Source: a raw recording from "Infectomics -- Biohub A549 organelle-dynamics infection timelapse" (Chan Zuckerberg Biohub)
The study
Live A549 human lung adenocarcinoma cells carrying fluorescent reporters are imaged in 3D over time on Mantis, a combined label-free and light-sheet microscope. With this marker, 81 fields were filmed in each of three wells: uninfected (B2), dengue virus at MOI 5 (B3) and Zika virus at MOI 5 (B4).

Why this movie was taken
It is one field of the dengue well, part of a systematic collection on organelle dynamics during infection; it was not chosen for what it shows. Left panel: fluorescence, green = CAAX-mScarlet (plasma membrane), magenta = H2B-IFP (nucleus). Right panel: label-free phase of the same field, one plane only. There are 11 frames, 120 min apart, from 5 h to 25 h after infection (taking the archive's "hours post perturbation" as the first frame); 0.260 µm per pixel. Fluorescence is a projection that may not span the cells' whole depth, shown with gamma 0.7 and fixed contrast; the brightest parts can saturate. Bleaching, drift and focus are uncorrected. No channel reports which cells are infected. Fields of one well can overlap, so they are not independent replicates.

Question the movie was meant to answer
What, if anything, changes in the cells' membranes, nuclei and label-free appearance over this period in a dengue-exposed well, and does it differ from the uninfected and Zika wells?

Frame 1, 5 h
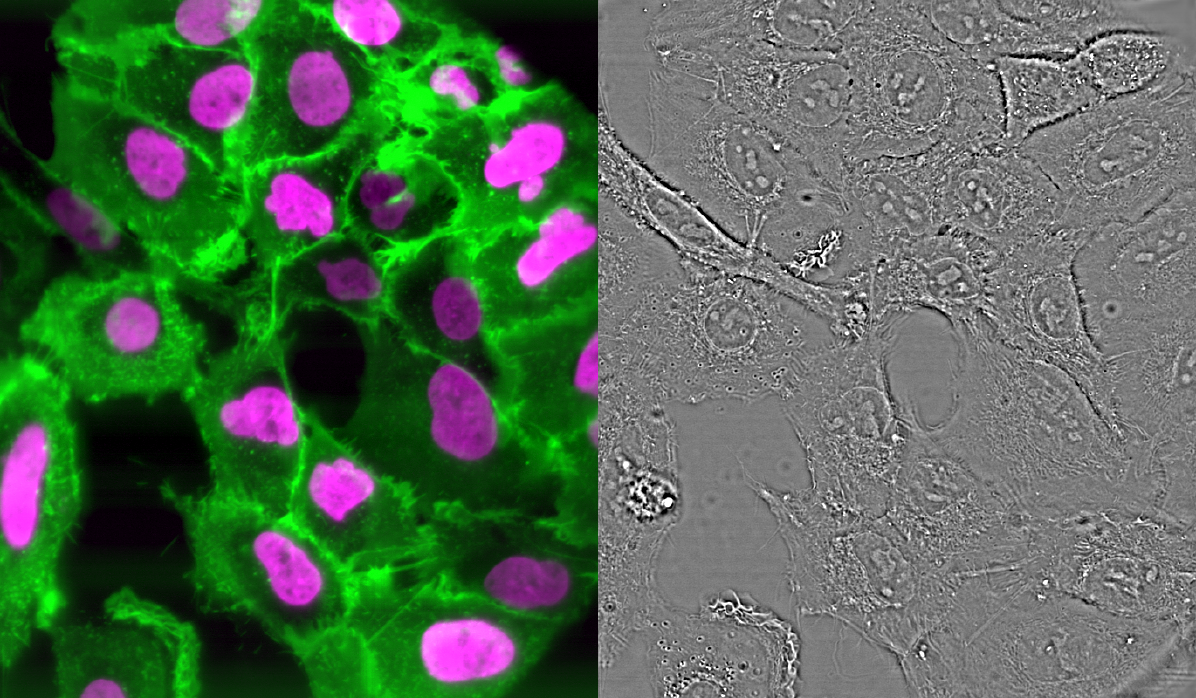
These A549 cells, an epithelial line from a lung adenocarcinoma, are living as a spread, incompletely closed sheet. CAAX-mScarlet is anchored by its lipid tail to the inner face of the plasma membrane, so it is strongest where membrane stacks up: at cell-cell contacts, in ruffles and along fine protrusions at free edges. H2B-IFP sits in chromatin, and phase adds nucleoli and perinuclear granules, probably a mix of mitochondria, vesicles and lipid droplets.

Dengue virus enters by endocytosis and, in other work, copies its RNA on remodelled ER, with new virions usually leaving from roughly half a day onward. Neither reporter marks the ER or virus, so this movie can show mainly downstream effects on adhesion, shape, division and survival.

At 5 h most cells look viable and in interphase: they are flat, with clear nucleoli and intact borders, and one cell beside a gap carries a thick ruffle and refractile granules around its nucleus. Several nuclei are already lobed and H2B brightness varies widely. Uninfected fields at 5 h also hold lobed, satellite-bearing and unequally bright nuclei, so an aneuploid tumour line with uneven reporter expression explains this without infection. A tight refractile cluster over the left-edge cell has no separate H2B or CAAX body, so it is more likely granules packed in that cell than a dying neighbour, although a body above the projected depth is possible. Nothing here identifies an infected cell.

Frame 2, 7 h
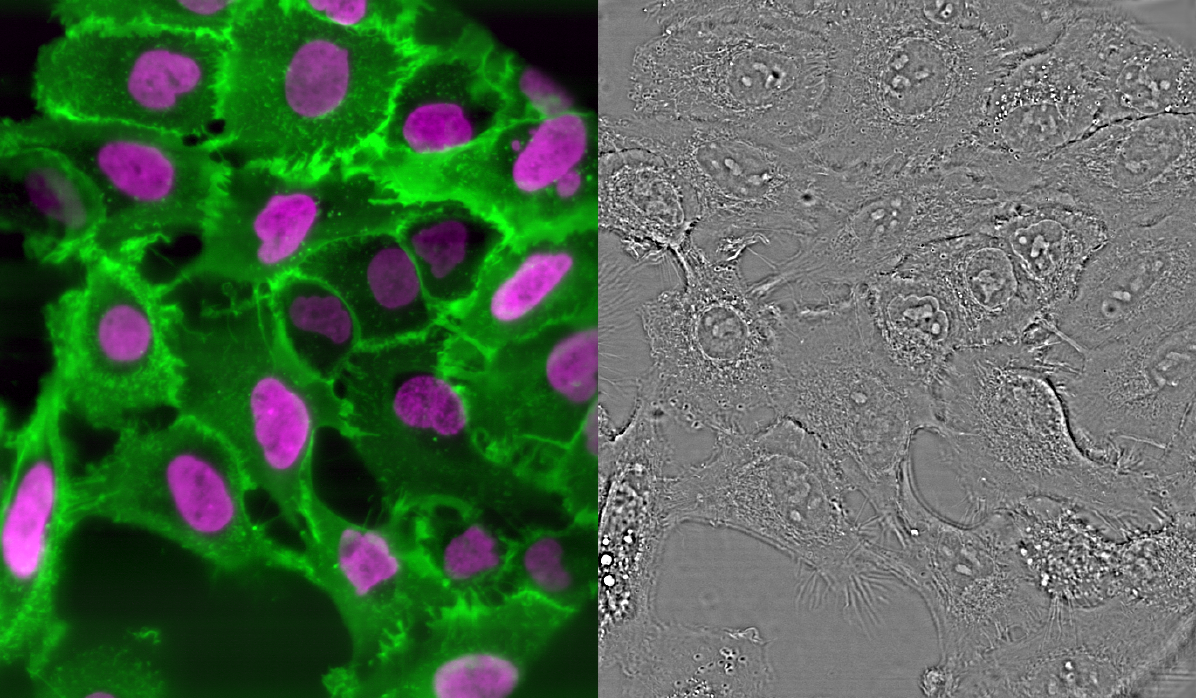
The cells stay motile and remodel the sheet rather than break down. At the central gap, the cell below it has moved and spread away from its old edge, while fine membrane fibres still cross the gap, probably retraction fibres left behind on the substrate. The spindle-shaped cell that stretched across the upper left has pulled in its long process and become compact, and the ruffle on the cell at the lower gap has largely gone. This is ordinary actin-driven protrusion and retraction; two-hour spacing makes some identities uncertain.

Two of the deeply lobed nuclei appear smoother and more oval, so some lobing is probably reversible, perhaps set by how tautly the cell spreads the nucleus. This weakens my fixed-aneuploidy reading, though the nucleus with small satellite bodies keeps them. H2B is dimmer in many nuclei; uninfected fields lose signal over the same interval, so bleaching is the likelier cause than infection.

Refractile granules, already present at 5 h in the left-edge and lower-gap cells, now fill the left-edge cell and also stand out in cells at the upper right and lower right. They may be lipid droplets or vesicles, and a focus shift could add to the newer ones. I see no clear mitosis or death, and nothing specific to dengue.

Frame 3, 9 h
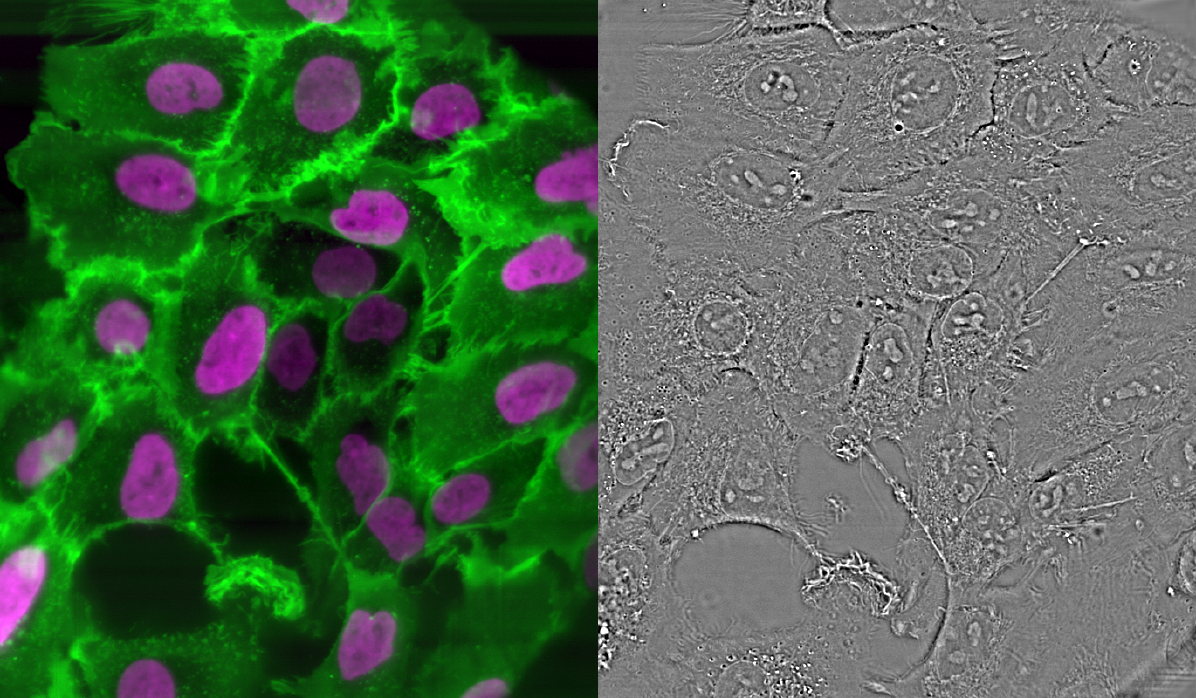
The sheet keeps rearranging by migration, closing one gap while opening another. The cell at the centre has moved up toward its neighbours and probably failed to release its rear adhesion: a thin, beaded membrane tether now spans the bare substrate it left, down to a cell on the far side. The beads may be membrane gathering as tension falls. The cell left of this gap holds a smooth, inward-curving edge, typical of a contractile actin arc pulling between adhesions, and a fan-shaped, ruffled lamellipodium, probably its own, pushes out on a narrow neck. At the upper left, a cell has spread a broad lamella into open space.

The three weakly H2B-labelled cells appear to have moved together and stayed dim, which supports stable expression differences. The refractile granules have faded in the lower-right cells, but they persist in the left-edge, lower-gap and upper-right cells. They are therefore a lasting trait of some cells rather than a wave spreading through the sheet, with focus probably explaining part of the variation. I see no clear mitosis or death, and such motility does not require infection.

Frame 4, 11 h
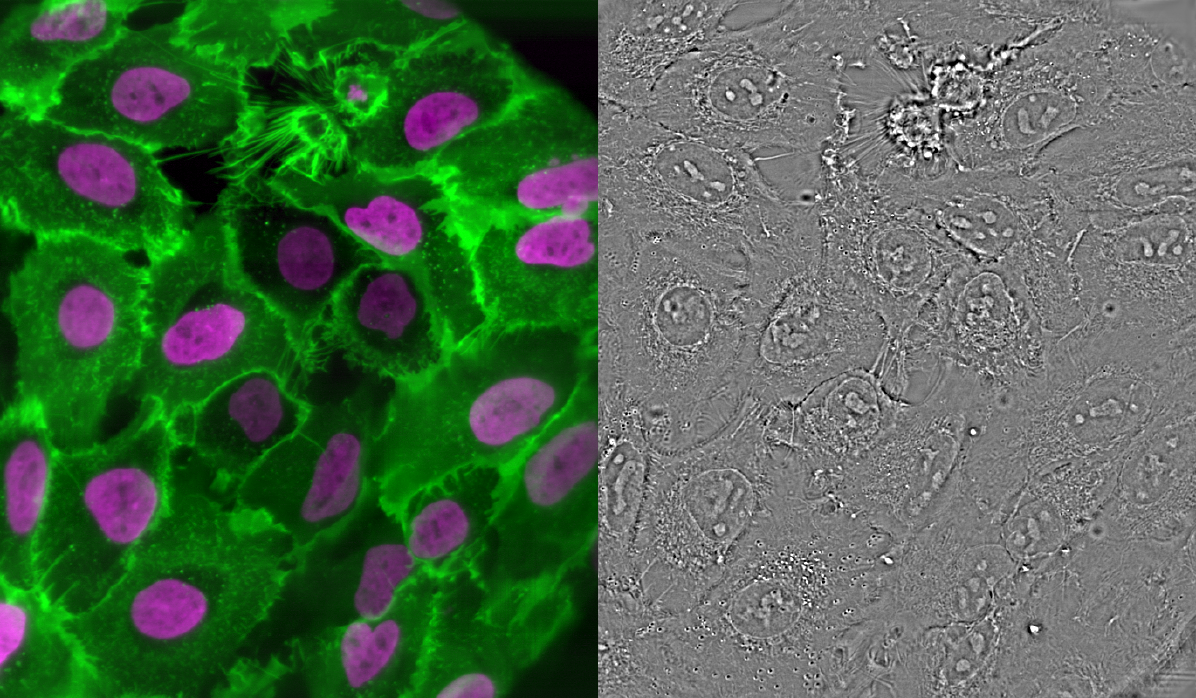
The first cell in this field to leave the flat state has rounded up, and division is the likelier reading than death. The broad cell at the top centre, with a large, intact nucleus at 9 h, has been replaced by two small adjoining bodies, refractile in phase. CAAX-rich retraction fibres radiate from them to its old footprint, some reaching its neighbours. Mitotic cells keep such fibres as anchors for respreading, so this may be a pair of newly separated daughters. However, compact, irregular H2B shows in only one body; the other's chromatin may lie above the projected depth, but apoptotic shrinkage and fragmentation would also fit. Respreading would decide it.

Elsewhere the sheet heals: cells have spread over both lower gaps, the beaded tether is gone, and bare substrate has fallen from about 2,000 to 400 µm². One dim-H2B cell has separated from its two companions. The lower-left cell that has carried perinuclear granules since 5 h has helped to close the gap, and its granules are now spread around the nucleus; similarly flat neighbours lack them. These possible lipid droplets are thus a long-standing feature of this cell, not a new response, and nothing here identifies dengue infection.

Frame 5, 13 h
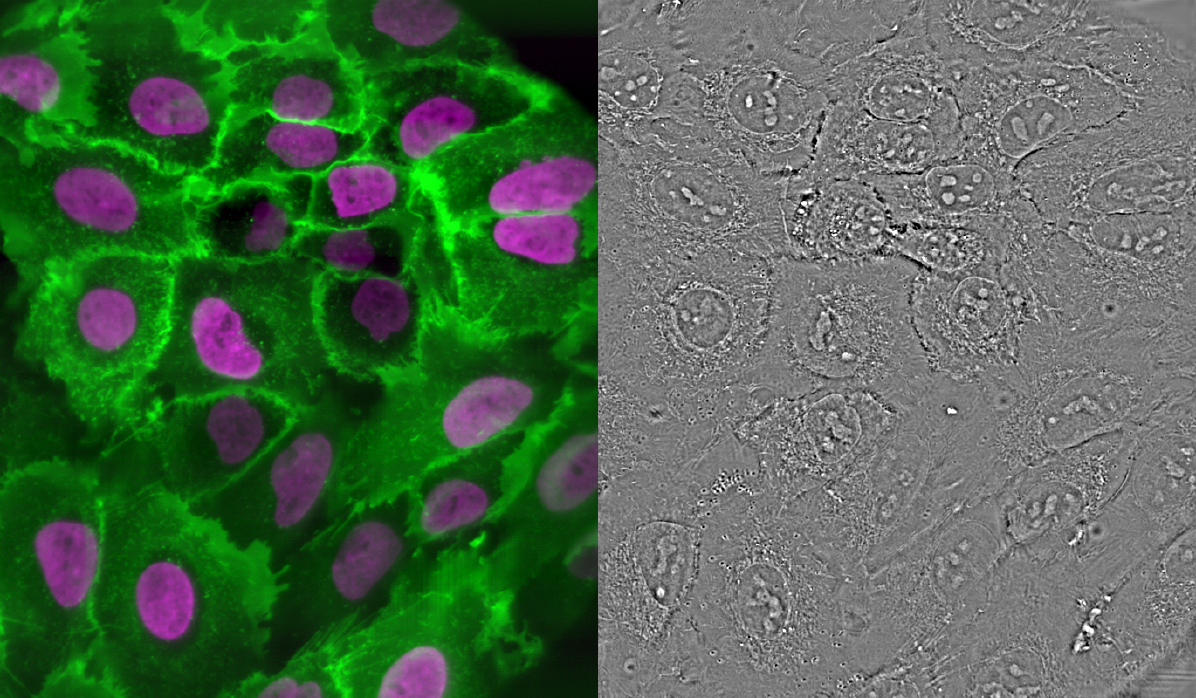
The rounded cell at the top centre has completed division, so the apoptosis alternative from 11 h can be dropped. Two flat daughters with similar H2B brightness and visible nucleoli now sit where the two bodies were, sharing a straight, CAAX-rich new contact. The chromatin missing from one body was therefore probably outside the projected depth. As they respread, probably along their retraction fibres, the daughters and their neighbours closed the gap.

Just below, a second division probably occurred entirely between frames. One dim-H2B interphase cell at 11 h has been replaced by two compact cells with smaller, equally dim nuclei, joined by a narrow, refractile junction that may hold a midbody. Two hours is enough for such a mitosis.

A central nucleus is now deeply indented, supporting reversible shape change. Granules are sparser around the lower-left nucleus, so they may have dispersed or left focus. These cells can still divide, but whether they are infected remains unknown.

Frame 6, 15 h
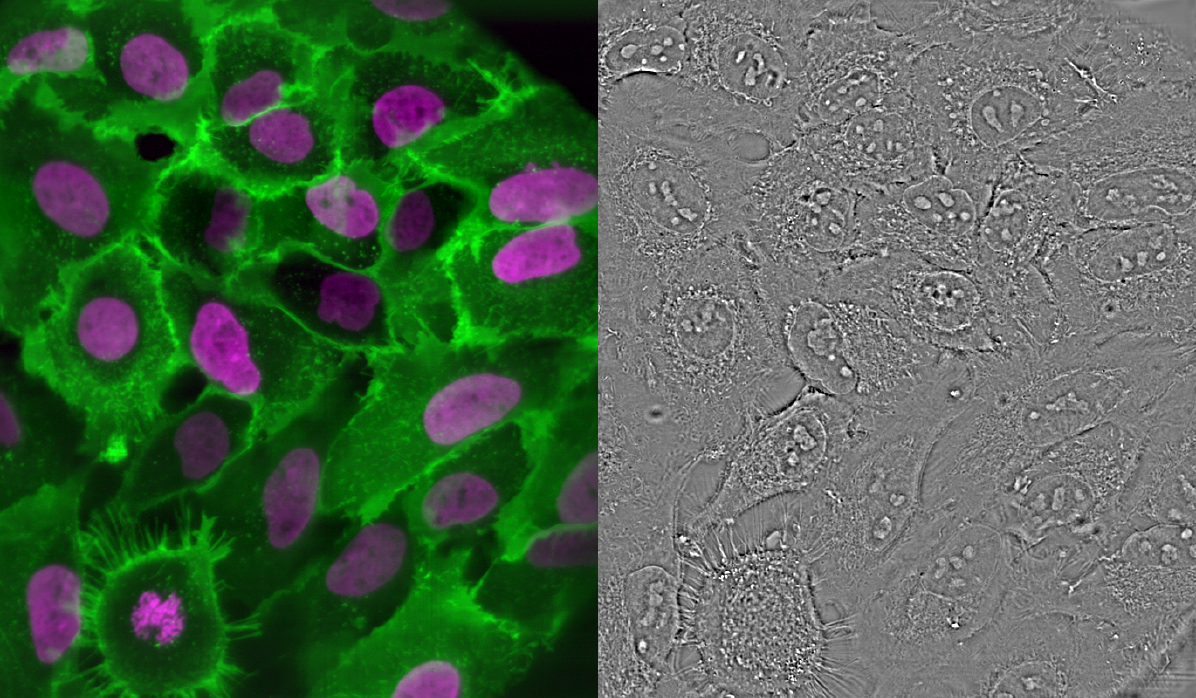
Another cell has entered mitosis, this time caught in the act. The flat lower-left cell of 13 h has drawn in its margins, leaving CAAX-rich retraction fibres all around it that probably anchor it to its old footprint. Its H2B is condensed into a jagged rosette, while in phase the nucleoli and nuclear outline have disappeared and granules fill the cytoplasm. The nuclear envelope has therefore probably broken down, and this looks like prometaphase, with chromosomes not yet in a clear plate. One frame cannot separate normal progress from delay.

The two dim-H2B cells I took for fresh daughters have flattened and probably moved apart, with the brighter-H2B neighbour now between them. Their refractile junction is gone, which fits completed abscission, though identities remain inferred. The top-centre daughters still share a contact.

Small smooth-edged gaps have opened elsewhere, probably where cells pulled apart. Cells are still entering division, but dengue's effect on that cannot be judged here.

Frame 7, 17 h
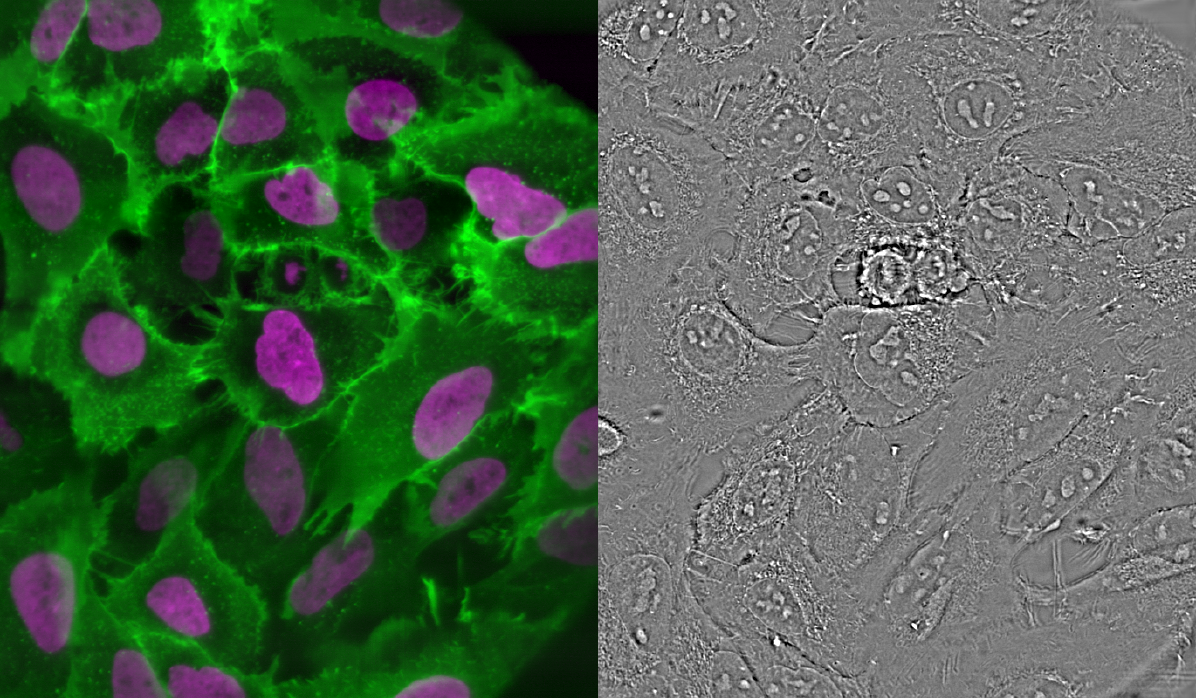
The third dim-H2B cell, flat with a lobed interphase nucleus at 15 h, is now dividing. Two small, compact H2B masses lie about 13 µm apart, each within its own rounded, refractile body, so this is probably late anaphase or telophase, with the cleavage furrow splitting the cell. The paired arrangement favours division over apoptotic fragments, though only respreading will settle it. Its neighbours stay close above and below, but fibre-crossed gaps have opened nearby, probably as rounding and neighbour movement stretched the contacts.

The lower-left mitotic cell has left mitosis: its rosette and fringe of fibres are gone, and flat cells with interphase nuclei and nucleoli occupy the area. Its daughters are probably among them, but I cannot pair them confidently. This argues against a long arrest at 15 h.

The top-centre daughters keep their straight shared contact, now turned as they shift position. Division evidently continues in this dengue-exposed well; whether these cells are infected is unknown.

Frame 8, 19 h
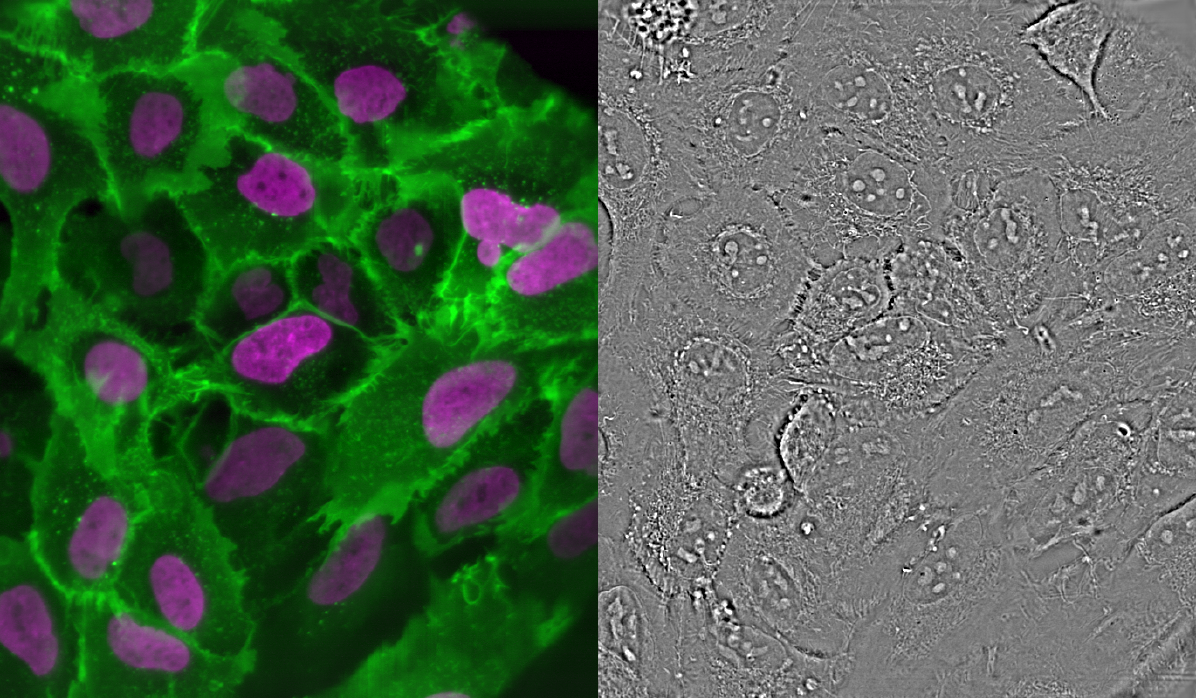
The dim-H2B cell caught dividing at 17 h has finished, so the death alternative can be dropped. Its two compact chromatin masses have become two equally dim, decondensed nuclei in adjoining cells with visible nucleoli. Their irregular outlines probably reflect recent nuclear reassembly, and a CAAX-rich contact separates them. As they respread, the fibre-crossed gaps beside them largely close, and the bright-H2B cell below turns its long nucleus nearly parallel to their shared border, probably as the sheet repacks. The older top-centre pair has moved apart and lost its straight contact, assuming I have followed the right cells.

Another cell has rounded up: the dim-H2B cell that left its companions at 11 h was flat in the lower-left sheet at 17 h, and its nucleus is now missing. In its place lie two refractile bodies, one slender and one round, with almost no H2B in projection. A fresh pair of daughters fits best, though death is not excluded. At the top left edge a flat cell with an intact nucleus has given way to a coarse, beaded refractile body with fibres around it and no visible H2B. It may be dying, or rounded for mitosis; the field edge hides the rest. A compact, angular cell at the upper right, with condensed, uneven H2B, also stays unresolved. I cannot call these viral cytopathic effect.

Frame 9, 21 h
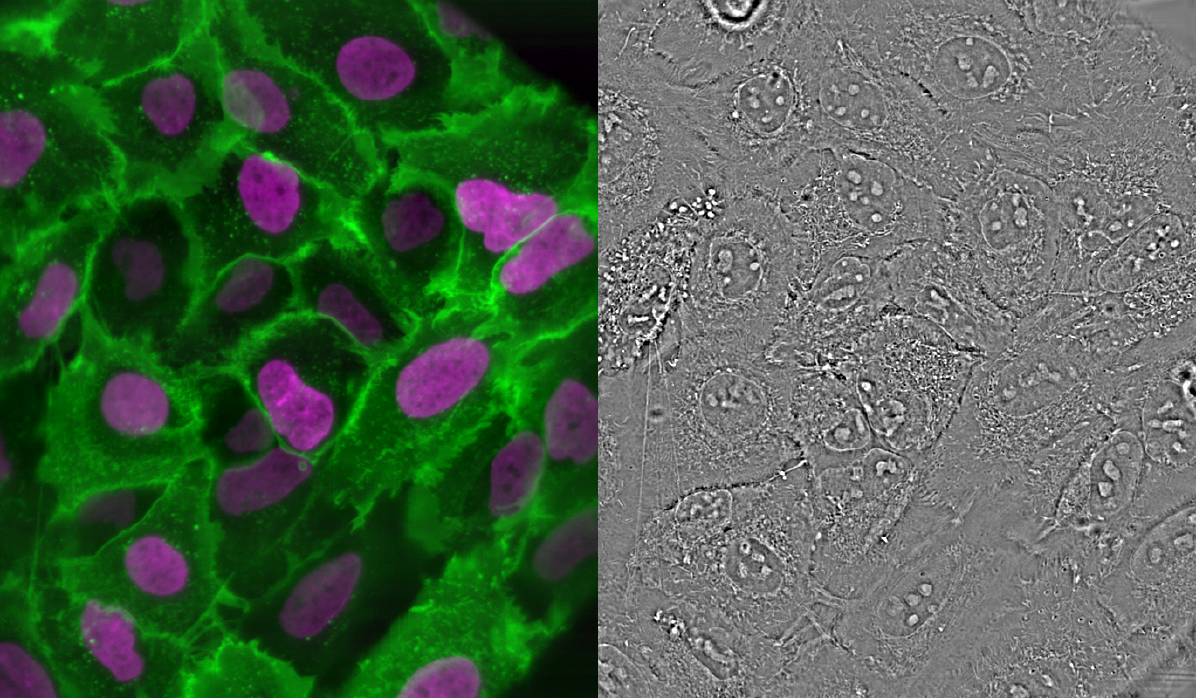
The dim-H2B cell that rounded in the lower-left sheet between 17 and 19 h probably divided rather than died. In place of the two refractile bodies are two flat cells with small, similarly faint nuclei and clear nucleoli, one against the bright-H2B cell and the other farther left. Their chromatin was probably out of the projected depth at 19 h. If so, all three dim-H2B cells that began together have now divided within about eight hours, as related cells with similar cycle timing might. The angular upper-right cell is no longer recognisable, so its fate stays open.

The beaded body at the top left edge is gone, and a smooth, round, refractile body now sits a little farther along that edge, with no flat daughters in view. If it is the same cell, death is likelier than division, but it is mostly outside the field.

The daughters from the 17 h division have moved apart and their nuclei are smoother, supporting nuclear reassembly. The bright-H2B cell has swung its nucleus steeply and indented it as neighbours repacked.

At the left edge, a granule-packed, contracted-looking cell has appeared, with long straight fibres running below it, probably left as it moved or retracted. Its H2B remains a single intact nucleus, so stress, rounding or migration all fit; infection is not shown.

